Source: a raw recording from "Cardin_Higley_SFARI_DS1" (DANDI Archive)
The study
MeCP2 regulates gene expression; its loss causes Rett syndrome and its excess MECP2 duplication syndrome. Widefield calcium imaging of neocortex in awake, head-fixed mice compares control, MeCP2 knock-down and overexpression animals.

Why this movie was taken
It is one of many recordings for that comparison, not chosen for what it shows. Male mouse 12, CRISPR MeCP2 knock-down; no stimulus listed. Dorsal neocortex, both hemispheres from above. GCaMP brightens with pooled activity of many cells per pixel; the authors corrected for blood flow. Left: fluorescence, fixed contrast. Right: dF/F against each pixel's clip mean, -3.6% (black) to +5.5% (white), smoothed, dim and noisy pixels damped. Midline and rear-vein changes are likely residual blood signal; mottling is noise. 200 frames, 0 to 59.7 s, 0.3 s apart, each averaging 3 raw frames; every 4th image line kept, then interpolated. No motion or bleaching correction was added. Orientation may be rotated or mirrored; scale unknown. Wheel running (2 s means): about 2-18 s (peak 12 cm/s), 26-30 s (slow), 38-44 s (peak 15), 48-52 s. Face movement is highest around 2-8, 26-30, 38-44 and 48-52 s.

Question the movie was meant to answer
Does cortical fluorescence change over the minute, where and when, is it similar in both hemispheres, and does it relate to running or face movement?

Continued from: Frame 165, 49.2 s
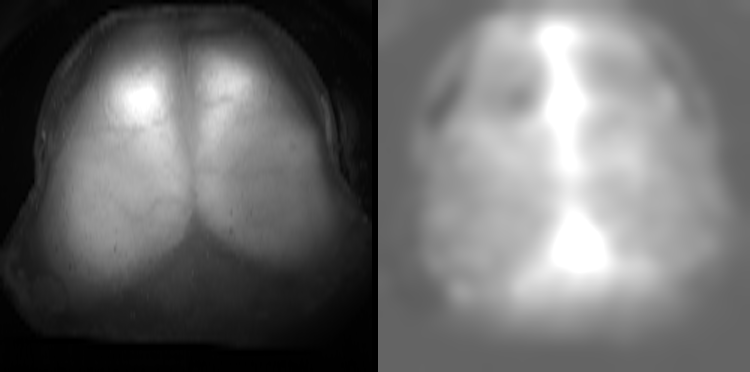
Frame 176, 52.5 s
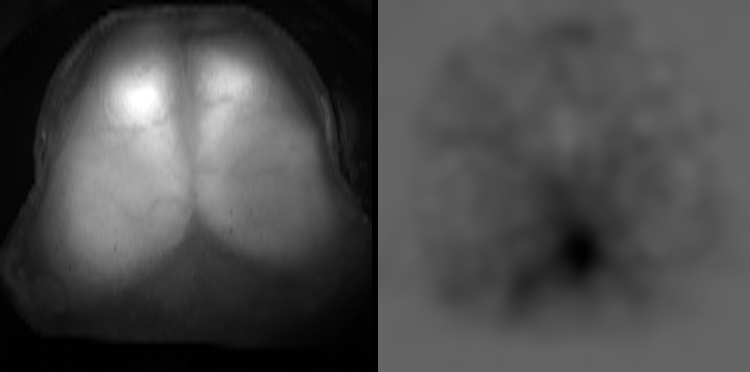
Both hemispheres reach the strongest activation of the movie so far, hold much of it for about a second, then quieten together before the listed run and face-movement bout ends near 52 s. At 49.5 s they lie about 3-4% above their means, higher in the dimmer-patch hemisphere, and paired foci beside the midline, probably limb sensorimotor, reach about 5%. At 49.8 s most cortex is still about 3% up and the foci exceed 4%. The confluence has already fallen below the ceiling, so this paired rise outlasts the sinus swing, which supports real firing. By 50.4 s the cortex remains about 2.5% up, with both frontal patches lower.

The fall at 50.7-51.0 s is steep, about 1.5% in the last 0.3 s, and leaves most cortex near its mean, with 1-1.5% in the area behind the brighter frontal patch. This resembles the 28.5 s remnant, probably limb somatosensory firing that outlasts the general burst, but here no clear counterpart appears opposite. By 51.9 s medial and posterior cortex lie about 1% below their means, as arousal drive probably wanes.

The confluence darkens, recovers by 51.3 s, then nears the display floor at 52.5 s while cortex changes much less, again suggesting venous volume change rather than firing.

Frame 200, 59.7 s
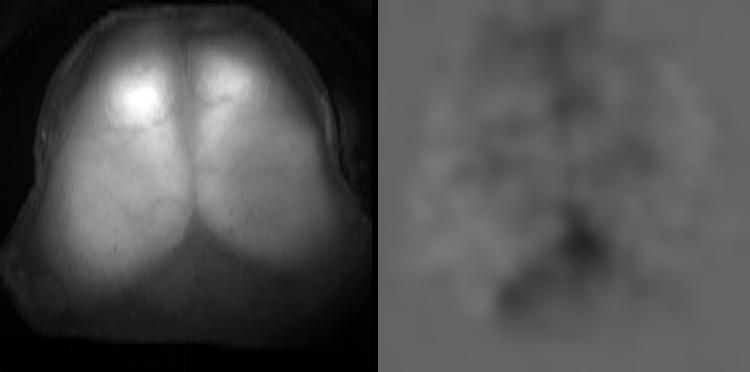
Both hemispheres sink into a post-run trough, then recover without listed running, so spontaneous or arousal-linked firing probably returns at rest. They lie about 1.5% below their means at 53.1 s and again at 54.9 s, when paired areas beside the midline, probably limb sensorimotor, are about 2% low while both frontal patches are less affected, as in earlier rests. After a brief lift at 55.2 s, lateral cortex recovers first, by 56.1 s. By 57.3 s most cortex is at its mean to about 1% above, highest posterolaterally in the brighter-patch hemisphere, perhaps visual. Face movement is modestly higher at 56-58 s than just before, which fits a small return of arousal. The weak rise fades to near the mean by 59.7 s, with paired medial areas slightly low again.

The venous confluence stays below its mean throughout and at or near the floor for most of 52.8-56.1 s, so venous blood at rest may have deepened the trough.

Over the minute, the largest cortical rises are mostly bilateral and cluster around movement, but weaker ones occur at rest and running can outlast activation. This cannot isolate an effect of MeCP2 loss.

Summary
Pooled GCaMP signal rises when many cortical neurons fire and calcium enters them. Callosal connections and shared arousal input, known from other mice, probably keep the hemispheres coordinated. The cortex starts slightly below its mean, dips by 2.1 s, then rises broadly at 2.4-2.7 s as the first bout begins. Further rises and drops follow during that run, with the deepest trough at 18.6-19.2 s after it ends. A second activation starts at 26.1 s, peaks at 27.6-27.9 s, collapses by 28.5 s and partly rebounds. After low-activity rest, both hemispheres rise together at 37.8 s, stay high through most of the fastest run, and are back at their means by 44.1 s. The last bout brings a rise from 48.3 s, the largest of the minute at 49.5 s, which ends abruptly by 51.0 s. Troughs at 53.1 and 54.9 s and a weak recovery at 57.3 s follow, and by 59.7 s most cortex is near its mean. Rapid swings along the venous sinuses probably reflect changes in venous blood, since the cortex does not move visibly sideways; they may distort nearby cortical signals.

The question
The movie answers partly. Fluorescence clearly changes, usually in both hemispheres, most strongly in medial, sensorimotor and sometimes posterior cortex (2.7, 27.6-27.9, 37.8-42.9, 49.2-50.4 s). The hemispheres follow each other closely (correlation 0.98); the drop near 5.1 s is clearly lopsided and that at 15.3 s only slightly. In 2 s means the cortex correlates with running (0.61) and face movement (0.59), and paired medial troughs recur in rest (19.2, 32.7, 47.1-47.7, 54.9 s). Yet the cortex falls during running at 5.1 and 15.3 s, and rises weakly at rest at 57.3 s. Running and face movement mostly overlap, and their 2 s bins cannot establish order. The cortex also follows the venous confluence here (0.89), so some of the shared signal may be blood. In another recording of this mouse, however, it relates to running (0.53) with little link to the confluence (0.23). A control mouse shows similar sinus swings and running-linked rises, so these need not come from MeCP2 loss, and one knock-down mouse cannot show its effect.

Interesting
1. Anterolateral frontal cortex responds at about two-thirds of the hemisphere average. It falls further behind at the 2.7 s onset, but there is no consistent delay. Movement may recruit medial and posterior networks more strongly. Confidence is low to moderate, because bright unresponsive fluorescence could reduce its dF/F; the brighter frontal patch is also weak in this mouse's other recording. Atlas registration and averaging over many onsets, with a calcium-independent control channel, would test this.

2. A focus in or near the area behind the brighter frontal patch repeatedly outlasts broader activity: one-sided at 4.8-8.4 s, with a weaker counterpart at 28.5 s, and one-sided again at 51.0 s. Limb somatosensory firing may persist as arousal wanes. Confidence is low to moderate. Limb tracking, sensory mapping and local electrical recording could identify its source.

3. The venous confluence swings more than 9% between 48.9 and 49.2 s without visible sideways displacement. In other mice, large draining veins lose haemoglobin early in running (PMC11931294), and cortex expressing calcium-insensitive GFP brightens by about 1% at running onset (PMC12119086). Confidence is high that firing is not the main cause and moderate for a venous volume change over tilt. Full-rate imaging with haemoglobin-sensitive reflectance, vein diameter and GFP-only mice would help separate them.

